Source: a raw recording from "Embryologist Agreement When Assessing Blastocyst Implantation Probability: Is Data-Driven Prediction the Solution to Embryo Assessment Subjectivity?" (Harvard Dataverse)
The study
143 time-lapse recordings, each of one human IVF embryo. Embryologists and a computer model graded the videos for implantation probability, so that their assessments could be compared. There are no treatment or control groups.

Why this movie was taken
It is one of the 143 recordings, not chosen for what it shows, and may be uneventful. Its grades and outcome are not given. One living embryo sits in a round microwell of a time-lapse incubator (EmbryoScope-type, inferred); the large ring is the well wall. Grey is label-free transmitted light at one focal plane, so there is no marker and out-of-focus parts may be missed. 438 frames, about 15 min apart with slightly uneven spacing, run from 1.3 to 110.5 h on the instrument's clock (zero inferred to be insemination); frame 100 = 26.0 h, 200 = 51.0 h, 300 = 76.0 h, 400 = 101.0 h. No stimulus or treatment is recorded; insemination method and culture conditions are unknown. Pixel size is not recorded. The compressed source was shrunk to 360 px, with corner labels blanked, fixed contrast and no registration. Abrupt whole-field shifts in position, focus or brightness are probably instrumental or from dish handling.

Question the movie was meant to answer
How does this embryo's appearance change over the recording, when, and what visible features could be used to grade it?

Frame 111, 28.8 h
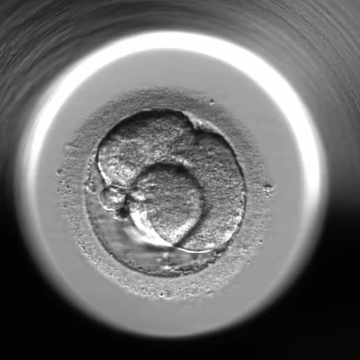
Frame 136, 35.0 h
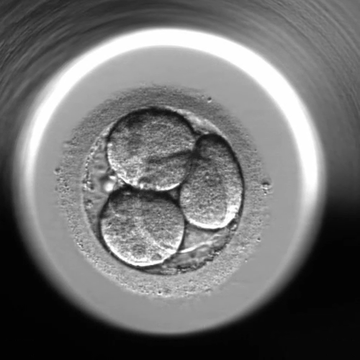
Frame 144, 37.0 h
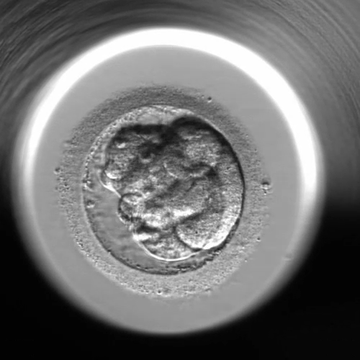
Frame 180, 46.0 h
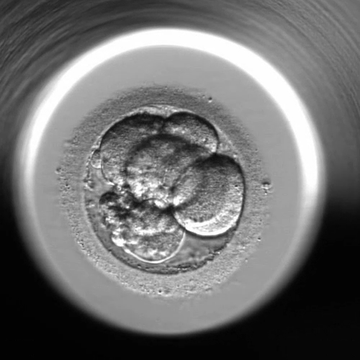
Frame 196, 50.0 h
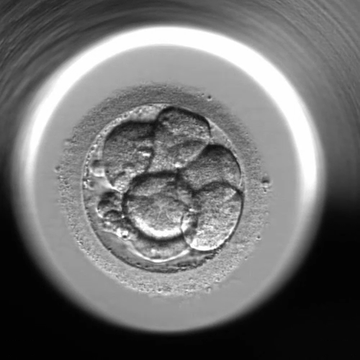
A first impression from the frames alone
Violent blebbing is synchronous and confined to the lineage of the abnormally split half. Seen: both smaller blastomeres are smooth at 35.5 h, begin distorting together at about 36.0 h and are lobed by 37.0 h; the adjacent daughter of the normally dividing large cell stays comparatively smooth, and vesicles persist afterwards. Inference: the bad first division may have passed on a defect (extra centrosomes, missegregated chromosomes, thin cortex) that surfaces as fragmentation one cycle later. The tight synchrony could also mean the two cells were still joined by a cytoplasmic bridge. The embryo supplies its own control because the sister lineage shares the medium and zona.

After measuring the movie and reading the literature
Daughters of a double-split cell divide raggedly together
In this one human IVF embryo, the two cells made when one half split again within about an hour both began their next division in the same 15-minute frame and became lobed, and fragments then persisted mainly around one of them, while the other half had divided cleanly about three hours earlier.

First, what cannot be tested here: the cause. No chromosomes, centrosomes or membranes are labelled, R2 is mostly out of view, and lineage bias across recordings was not measured.

The embryo first cleaves at 22.75 h. Within about an hour one half divides again while the other half, R, stays whole. The timing fits direct cleavage (5 h or less), although clear nuclei, also required there, are not resolved in the smaller cells A and B.

R divides at about 33.4 h into smooth daughters. A and B stay round until 35.75 h, and both start to deform in the frame at 36.0 h. Image change rises from about 0.04 to 0.15 and 0.24, then peaks at 0.68 and 0.88. R1, the visible daughter of R, peaks at 0.20 and appears pushed rather than lobed. The well does not move.

The first reader's control needs correction: R1 is in interphase, so its smoothness proves little. R's own division is fairer. In the first 11 frames, change exceeded 0.15 in 2 for R, 9 for A and 10 for B. The measure is not specific to blebs: it is also high at R1's division, which looks clean by eye, and texture doubled at R's clean division as well as in B. The blebbing contrast therefore rests on the images, with motion as support. By eye, 2 of 2 daughters are lobed, but lasting vesicles lie mainly near B, and A's area later contains smooth cells. 'Confined' is shown for R and R1 only, and a single focal plane could hide blebs on R2.

Synchrony has an ordinary reading. A and B are sisters that divide about 12 h after birth. In the two normally cleaving movies opened, sister cells also divide within about two frames, and in WKLV_1328 both are briefly lobed. A bridge is unnecessary and unseen. CXTQ_1463, the one other abnormal first division seen, also fragments on its abnormal side; that is a by-eye parallel, not a rate.

An inherited spindle or chromosome defect is plausible from papers linking multipolar division to fragmentation and to affected lineages. Small size or the fragments already at the A/B furrow could suffice. The embryo still formed an expanded blastocyst.

The source paper was not open; its record does not mention this. The nearest opened paper is PMC5132229. I judge this a case of a known kind. What I did not find in print is the within-embryo, phase-matched comparison, and here it has been made in one embryo.

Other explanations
1) Cytoplasmic bridge between A and B. For: same-frame onset. Against: ordinary sisters are as synchronous; the bodies look separate at frames 130-139, though a thin bridge could not be seen. 0.05.
2) Cell-cycle phase: R1 is smooth because it is in interphase, and lobing is ordinary mitotic motion. For: WKLV lobes too. Against: R's own division showed none and 2 of 11 active frames versus 9 and 10. 0.4 as a full account of A, 0.15 of the lasting fragments near B.
3) Smaller size, position, or fragments already at the A/B furrow (frames 91-113) make the division ragged without inherited nuclear damage. Cannot be excluded; 0.35.
4) Focus or stage artefact as the cause of the deformation. Well fixed within 0.2 px, change is local and vesicles last; below 0.02.
5) B is dying rather than dividing. It starts with A after a normal interval, but no nucleus is seen; 0.15.

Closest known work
Nearest opened: PMC5132229 (passages read): direct unequal cleavages in 21,261 embryos; first-cleavage type 9.8%; three daughters or an interval of 5 h or less; most such daughters are excluded and occasionally degenerate. Same: cleavage timing class and trouble confined to the abnormal daughters. Differs: passages read do not score fragmentation at those daughters' next mitosis against the sister lineage; they require visible nuclei, not resolved in A and B.
PMC5575028 (opened): tripolar mitosis partitions the genome to clones; a later abnormal mitosis affects only part of the embryo. Differs: chromosome profiles, not bleb timing.
PMC10875028 (passages read): review; multipolar divisions at zygote or 2-cell stage correlate with chromosome-containing fragments; fragmentation during or following the abnormal division. Differs: no within-embryo next-cycle comparison in passages read.
Not opened: PMC6396419 (tried, not open); PMC9528162 (abstract only); PMC6077517 (abstract only).
Left as new: only the within-embryo, phase-matched comparison, in one embryo.

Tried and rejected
Tests the claim needs that could not be run: chromatin or centrosome labelling (cause), other focal planes (R2), dye transfer or membrane label (bridge), and scoring the 143 recordings (lineage bias; only 4 could be seen). Not run: the per-cell motion measure in the other three movies, which were judged by eye.
Came out against or uninformative: whole-field frame difference found no event above twice the median in the main movie; 1-NCC did not distinguish R1's clean division; LoG texture also doubled at R's clean division. Nuclei of A and B could not be counted: R's is visible at frames 116-122, but B shows only small round bodies at frames 136-140, vacuoles or micronuclei. The late bleb-covered cell (frames 350-385) could not be traced to A or B.
Data excerpting: the 15-min interval limits 'synchronous' to one frame. A single focal plane and compressed, downsized video can hide blebs on R2 and make out-of-focus cells look smooth, so 'confined' could be partly a focal-plane effect. They would not create the local deformation and lasting vesicles. No projection or averaging was used in the source frames.

